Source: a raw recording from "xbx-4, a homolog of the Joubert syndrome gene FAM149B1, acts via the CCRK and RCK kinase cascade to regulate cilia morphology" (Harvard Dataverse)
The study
The authors study XBX-4, the worm homolog of the Joubert syndrome protein FAM149B1, in sensory cilia. The deposit holds live recordings of GFP-tagged XBX-4 in amphid, phasmid and AWA cilia, in wild type and dyf-18 mutants, with kymographs and particle velocity measurements. DYF-18 is the worm's CCRK kinase.

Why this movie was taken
It is one of many recordings made to examine XBX-4 movement in cilia with and without DYF-18. All recordings were deposited, including ones filed as not moving or discarded, so movement should not be assumed. It shows the head of a live dyf-18(ok200) worm, imaged at the cilia of the AWA olfactory neuron. Grey is XBX-4::GFP, expressed from a gpa-4-derived AWA promoter (promoter and tag order inferred from the file name); dendrites and autofluorescence may also appear. Single plane, one channel (488 nm), 319 frames, 0.301 s apart, 0 to 95.6 s; 512 x 512 px, 0.133 µm per pixel (about 68 µm across). No stimulus is recorded; age, immobilisation and orientation are unknown. Lightly smoothed, fixed contrast with gamma 0.61 (bright spots may clip), no bleach correction. The stack was probably motion-aligned, so shifting black edges and whole-image jumps or rotations can be artefacts.

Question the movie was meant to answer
Where is XBX-4::GFP in AWA cilia of a dyf-18 mutant, and does any of the signal move along them during the recording?

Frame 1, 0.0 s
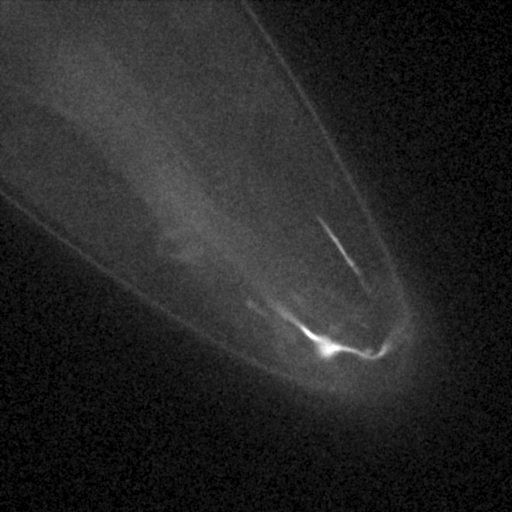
AWA is one of a bilateral pair of olfactory neurons that sends a dendrite forward to the nose, where it ends in a cilium, normally a branched one, embedded in the amphid sheath cell. Kinesin-2 motors carry intraflagellar transport (IFT) trains from the ciliary base outward, and dynein returns them. In other work, DYF-18/CCRK activates the kinase DYF-5 to restrain cilium length and shape the AWA cilium (PMC9391949). This recording asks whether XBX-4 still enters AWA cilia without DYF-18, and whether it travels there. At typical worm IFT speeds of about 0.5 to 1.3 µm/s, particles would advance roughly 0.15 to 0.4 µm per frame, so transport should be resolvable.

At the start, XBX-4::GFP is concentrated in one neuron close to the nose tip. The strongest signal fills a swelling, probably the ciliary base or the dendrite's tip, flanked by a bright process running back along the head and a thinner one curving forward for about 7 µm, probably the cilium, which then dims over a further 3 to 4 µm toward the nose cuticle. XBX-4 therefore seems able to reach beyond the base. A separate, straight, weaker process about 9 µm long lies on the other side of the head. It may belong to the partner AWA, or it may be a folded-back distal part of this cilium; in another dyf-18 recording of this set, the AWA cilium loops near the nose and runs rearward. The faint pharynx and cuticle are probably autofluorescence. Movement cannot be judged from one frame.

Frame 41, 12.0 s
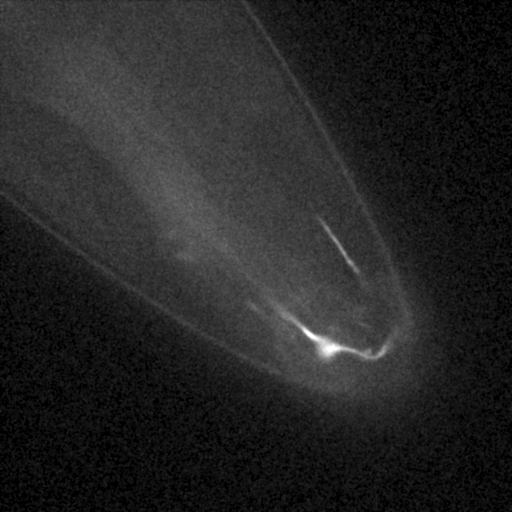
XBX-4 is moving outward along this AWA cilium without DYF-18. Over the first 12 s, faint packets emerge at the nose-ward edge of the swelling and advance through the curved process toward its bend at about 0.7 µm/s, close to the 0.75 to 0.8 µm/s of outward IFT in the middle segments of other worm cilia (PMC3112216). Kinesin-2-driven trains therefore probably carry XBX-4, and the swelling behaves like the ciliary base that feeds them. The packets are only slightly brighter than the continuous signal around them, so much of the XBX-4 must lie between trains, bound or diffusing, and return traffic cannot be identified with confidence.

The overall distribution stays the same, with the swelling as the brightest pool, so the outward flow is balanced by return or loss that is harder to see.

In the straight process across the head, packets run the other way, from its nose-ward end rearward, at about 1.4 to 1.5 µm/s. If this is a folded-back cilium, as seen in another dyf-18 recording, rearward along the head is still outward along the cilium; in a partner dendrite it would instead be transport toward the cell body.

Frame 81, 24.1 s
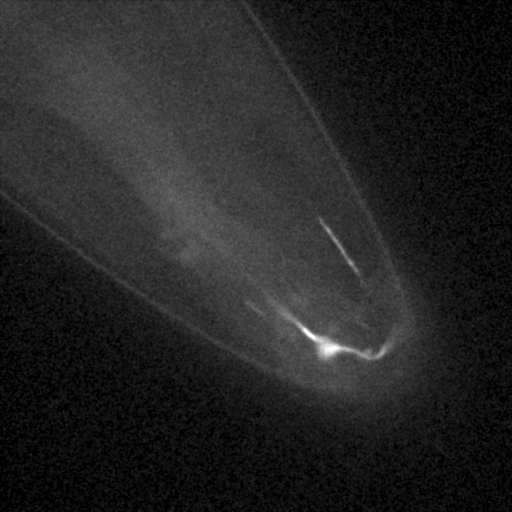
Outward XBX-4 transport continues in this dyf-18 AWA cilium. One clear train leaves the edge of the swelling at about 15 s and reaches the bend near 23.5 s, covering roughly 6 µm at about 0.7 µm/s, with others running parallel to it. A single train therefore keeps its identity over most of the visible process, as expected of a processive motor-driven assembly and not of diffusion, which would blur it within a few seconds. Despite this traffic, the total pattern holds: the swelling remains the main reservoir and no pool grows at the far end of the visible process, so trains probably pass on beyond the focal plane or return unseen. The mutation is lifelong, so any redistribution caused by losing DYF-18 would probably have settled before imaging, and a stable profile does not mean DYF-18 is dispensable.

In the straight process across the head, a bright packet moves rearward between about 14 and 18.5 s, and the traffic there averages about 1.35 µm/s, twice the speed in the curved process and with no detectable traffic toward the nose. One-way movement at this speed resembles OSM-3-driven distal IFT, although dynein-driven transport can be as fast.

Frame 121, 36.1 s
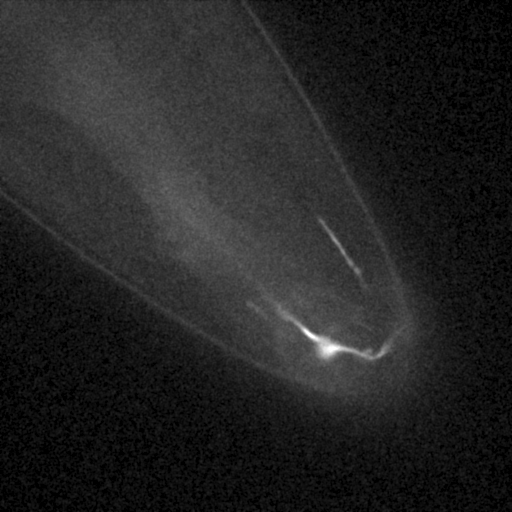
XBX-4 trains still leave the swelling and travel outward at about 0.6 to 0.7 µm/s in the main AWA cilium. A closely spaced group enters the process near 30 to 33 s and moves toward the bend, so entry looks irregular, with clusters and pauses, rather than evenly timed. Such bursts probably reflect how often trains are assembled and released at the base. The swelling is still the dominant pool, and a small persistent spur near the bend could be a short branch.

The dim stretch that continues about 3 to 4 µm from the bend toward the nose cuticle is unchanged, and the head stays almost still, so there is no sign of cilium growth or retraction. The cilium probably leaves the focal plane here, and its visible length is a minimum.

In the straight process across the head, changing bright patches are packets passing rearward at about 1.3 µm/s; they are weaker now than in the preceding interval, which suggests sparser or dimmer trains. Loss of DYF-18 neither empties the cilium of XBX-4 nor stops its transport.

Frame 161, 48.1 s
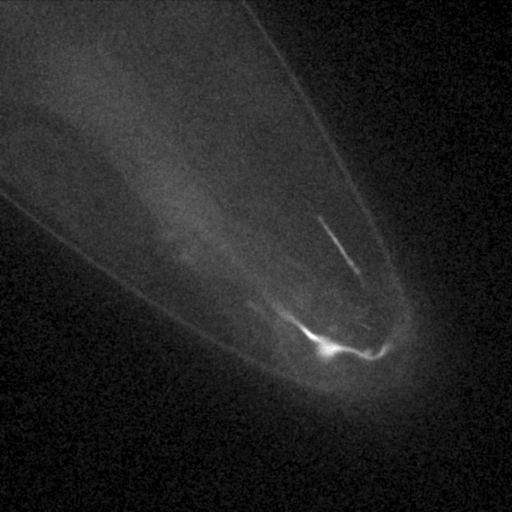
Outward transport of XBX-4 persists in the main AWA cilium at about 0.6 µm/s. The group of trains that entered just before this interval reaches the bend by about 39 to 41 s, and a new bright packet leaves the swelling at about 41 to 42 s. The steady look of the process, filled through its bend and small spur, is thus a balance maintained by continuing traffic and a large background pool, rather than a wholly static store. The dim outermost stretch toward the nose cuticle keeps its shape, with no build-up of XBX-4 where it leaves focus. A tip would be a likely place for trains to collect if their turnaround were blocked, so either this is not the tip or cargo is cleared there.

The short streak between the two processes also persists; it could be a fine ciliary branch at another depth.

In the straight process across the head, packets again move rearward only, at about 1.25 µm/s. Both processes therefore show directed transport without DYF-18.

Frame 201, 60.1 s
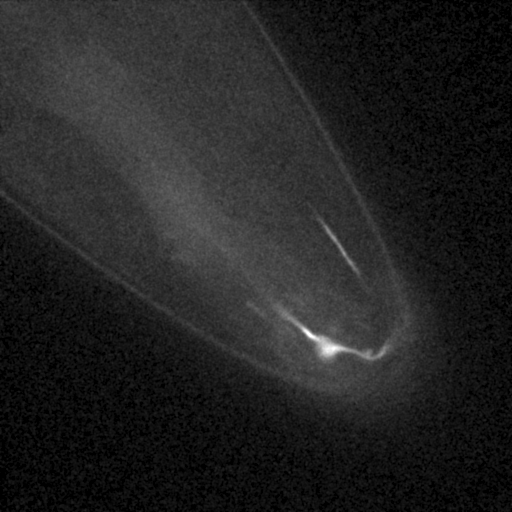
XBX-4 traffic is most obvious now in the straight process across the head. Two strong packets run along it rearward at about 1.35 µm/s, one between roughly 51 and 56 s and another between 55 and 60 s, while nothing moves detectably toward the nose. In the curved process of the main AWA neuron, outward trains continue at about 0.6 µm/s but stand out less than before. Traffic can therefore be strong in one process while weak in the other, as expected if trains enter in bursts and take many seconds to pass from one region to the next, or if the two belong to different neurons.

The twofold speed difference parallels worm channel cilia, where trains accelerate from about 0.75 to 1.2–1.3 µm/s once OSM-3 alone pulls them (PMC3112216). That fits the straight process being distal cilium, but identity is not marked here.

The swelling stays the dominant pool. The faint outermost stretch and the short streak between the processes also persist, so neither shows lasting growth, loss or exchange of XBX-4.

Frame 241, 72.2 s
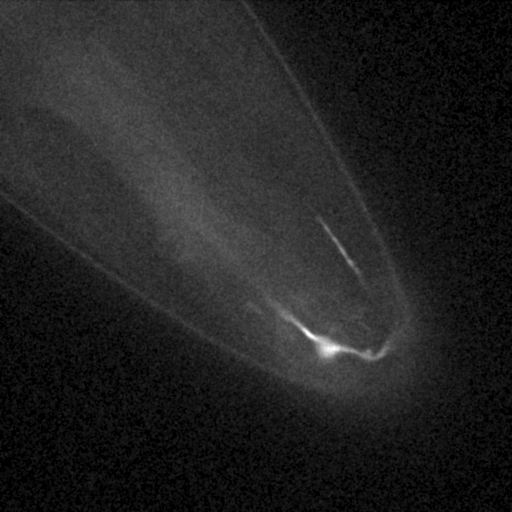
Entry of XBX-4 into the main AWA cilium briefly thins out, and the shortage itself travels. A dimmer gap leaves the swelling at about 59 to 60 s and moves toward the bend, followed by brighter trains, with movement averaging about 0.6 µm/s. A moving gap shows that supply from the base varies, and that the cilium inherits that variation as it is carried outward. The total pattern recovers, with the swelling still dominant and the process filled through its bend and spur, so this is a fluctuation and not a lasting loss.

The patchiness of the straight process across the head also comes from rearward packets, at about 1.5 µm/s. Its visible segment lies entirely behind the level of the main neuron's swelling, which would suit a partner AWA's distal dendrite if the two sides were symmetrical. However, fast traffic in one direction only is also what a folded-back cilium would show: in another dyf-18 recording, XBX-4 moves outward at about 0.6 to 0.7 µm/s near the base and at about 1.8 µm/s along a rearward-running distal limb. A recurved cilium is therefore at least as likely as a dendrite.

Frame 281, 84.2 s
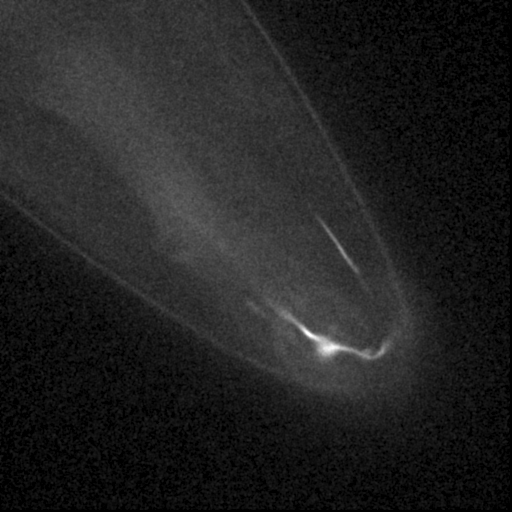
XBX-4 keeps moving outward in this dyf-18 AWA cilium at about 0.6 µm/s, with several trains leaving the swelling between about 70 and 80 s and crossing to the bend. After the earlier lull, this recovery shows that the base can still load trains repeatedly without DYF-18. The background pool remains strong between them, so the trains carry only part of the XBX-4 seen in the process.

The spur near the bend, the outermost stretch toward the nose cuticle and the short streak between the two processes all remain present in weakened form, dimming roughly with the rest of the head as GFP bleaches. None of them shows retraction or growth.

The straight process across the head again carries packets rearward, at about 1.25 µm/s, so its changes between patchy and smooth reflect how many packets are passing. Return traffic toward the nose is still not detectable there, nor clearly toward the swelling in the curved process; returning trains may be dimmer or carry less XBX-4.

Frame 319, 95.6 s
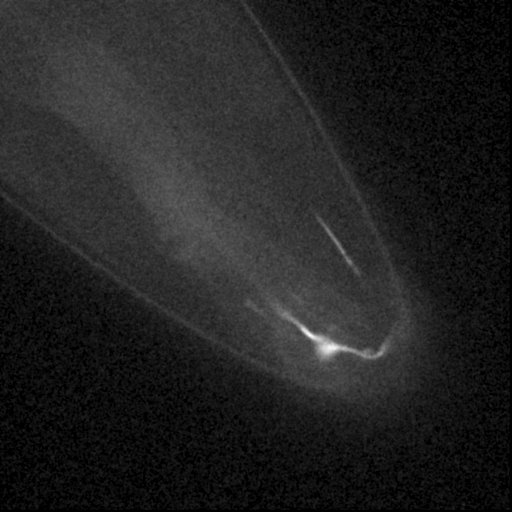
XBX-4 transport continues to the end of the recording in this dyf-18 AWA neuron, while its overall placement is much as it began: concentrated in the swelling and continuous through the probable cilium, including its bend and small spur. Outward trains still cross the curved process at about 0.6 µm/s, one of them reaching the bend near 90 s, and packets in the straight process across the head still run rearward at about 1.5 µm/s. All parts have lost roughly 12 to 25% of their signal, close to the 18% lost by the surrounding tissue, so this is mainly bleaching and not export. A brilliant dot beside the straight process at 86.0 s lies off it and lasts a single frame, so it is probably a detector event, not an XBX-4 particle.

Over 95 s, XBX-4 is therefore both present beyond the swelling and carried along the probable cilium without DYF-18, in a steady state of continuing outward traffic over a larger background pool. Whether that pool is bound or diffusing would need photobleaching recovery, and judging how DYF-18 tunes speed or train number would need matched wild-type measurements.

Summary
AWA sends a dendrite to the nose, where it ends in an olfactory cilium built and maintained by IFT. Kinesin-2 carries trains outward and dynein returns them; in other work, DYF-18 acts through DYF-5 to restrain cilium length and shape the AWA cilium (PMC9391949). In this dyf-18 mutant, XBX-4::GFP was concentrated in a swelling, probably the ciliary base or dendrite tip, and in the process just behind it. It also filled a thin, curved process, probably the cilium, brightly for about 7 µm and faintly for 3 to 4 µm more. This distribution held from 0 to 95.6 s, apart from uniform bleaching, yet XBX-4 kept moving within it. In every 12 s interval, trains left the nose-ward edge of the swelling and advanced toward the bend at about 0.6 to 0.7 µm/s. A straight, 9 µm process across the head carried packets rearward at about 1.35 µm/s (1.25 to 1.5). A dim gap travelled outward near 60 s, and the two brightest rearward packets passed between 51 and 60 s. The outermost stretch, spur and short streak persisted, without growth or retraction.

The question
The movie answers both parts. Location: from 0 to 95.6 s, XBX-4::GFP is strongest in the swelling and adjoining process and continues through the curved process, so it enters the AWA cilium without DYF-18, provided that process is the cilium; no independent marker confirms this.

Movement: yes. Part of the signal moves outward along the curved process throughout, at about 0.65 µm/s, close to the 0.75 to 0.8 µm/s of IFT in worm middle segments (PMC3112216). Return traffic is not clearly resolved. Most of the signal forms a continuous background whose mobility is unknown. In one wild-type recording of this set, XBX-4 also moved outward along the AWA stalk, at about 0.8 µm/s. Movement therefore does not require DYF-18, but one animal of each genotype cannot show whether DYF-18 alters speed or train number.

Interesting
1. XBX-4 moves twice as fast, and rearward, in the straight process. It could be the distal part of an overlong cilium that folds back near the nose, where OSM-3 alone would drive trains at about 1.2 to 1.3 µm/s (PMC3112216). Another dyf-18 recording shows such a looped cilium, slow near its base and faster (about 1.8 µm/s) along its rearward limb. Here, trains at the bend weakly match packets in the straight process about 16 to 18 s later, a correlation only marginally above chance. Confidence that it is ciliary is moderate, and that it belongs to the same cilium low; retrograde transport in a partner AWA remains possible. Z-stacks with membrane and OSM-3 markers would decide.

2. XBX-4 fills one curved process with only a small spur, whereas AWA in a wild-type recording of this set forks into several branches. Other work indicates that DYF-5, which DYF-18 helps activate, limits AWA cilium elongation and promotes branching (PMC9391949), so reduced branching is plausible, but a single plane could miss branches. Z-stacks in wild type and mutant would test it.

3. XBX-4 is bright in the narrow process immediately behind the swelling and weaker ahead of it, though gamma and possible clipping distort the ratio. It could mean a dendritic reserve, limited ciliary entry, or simply a thicker process or overexpression. Transition-zone and IFT markers, endogenous tagging and photobleaching recovery would separate these.

4. A faint streak lies beside the bright neuron's dendrite, apparently separate from it, with no resolvable movement. It could be an out-of-focus AWA neurite or cilium, or another neuron such as ASI, where full-length gpa-4 is active (PMC8377519), if the promoter fragment leaks. Confidence is low; an AWA-specific membrane marker and z-stacks could identify it.

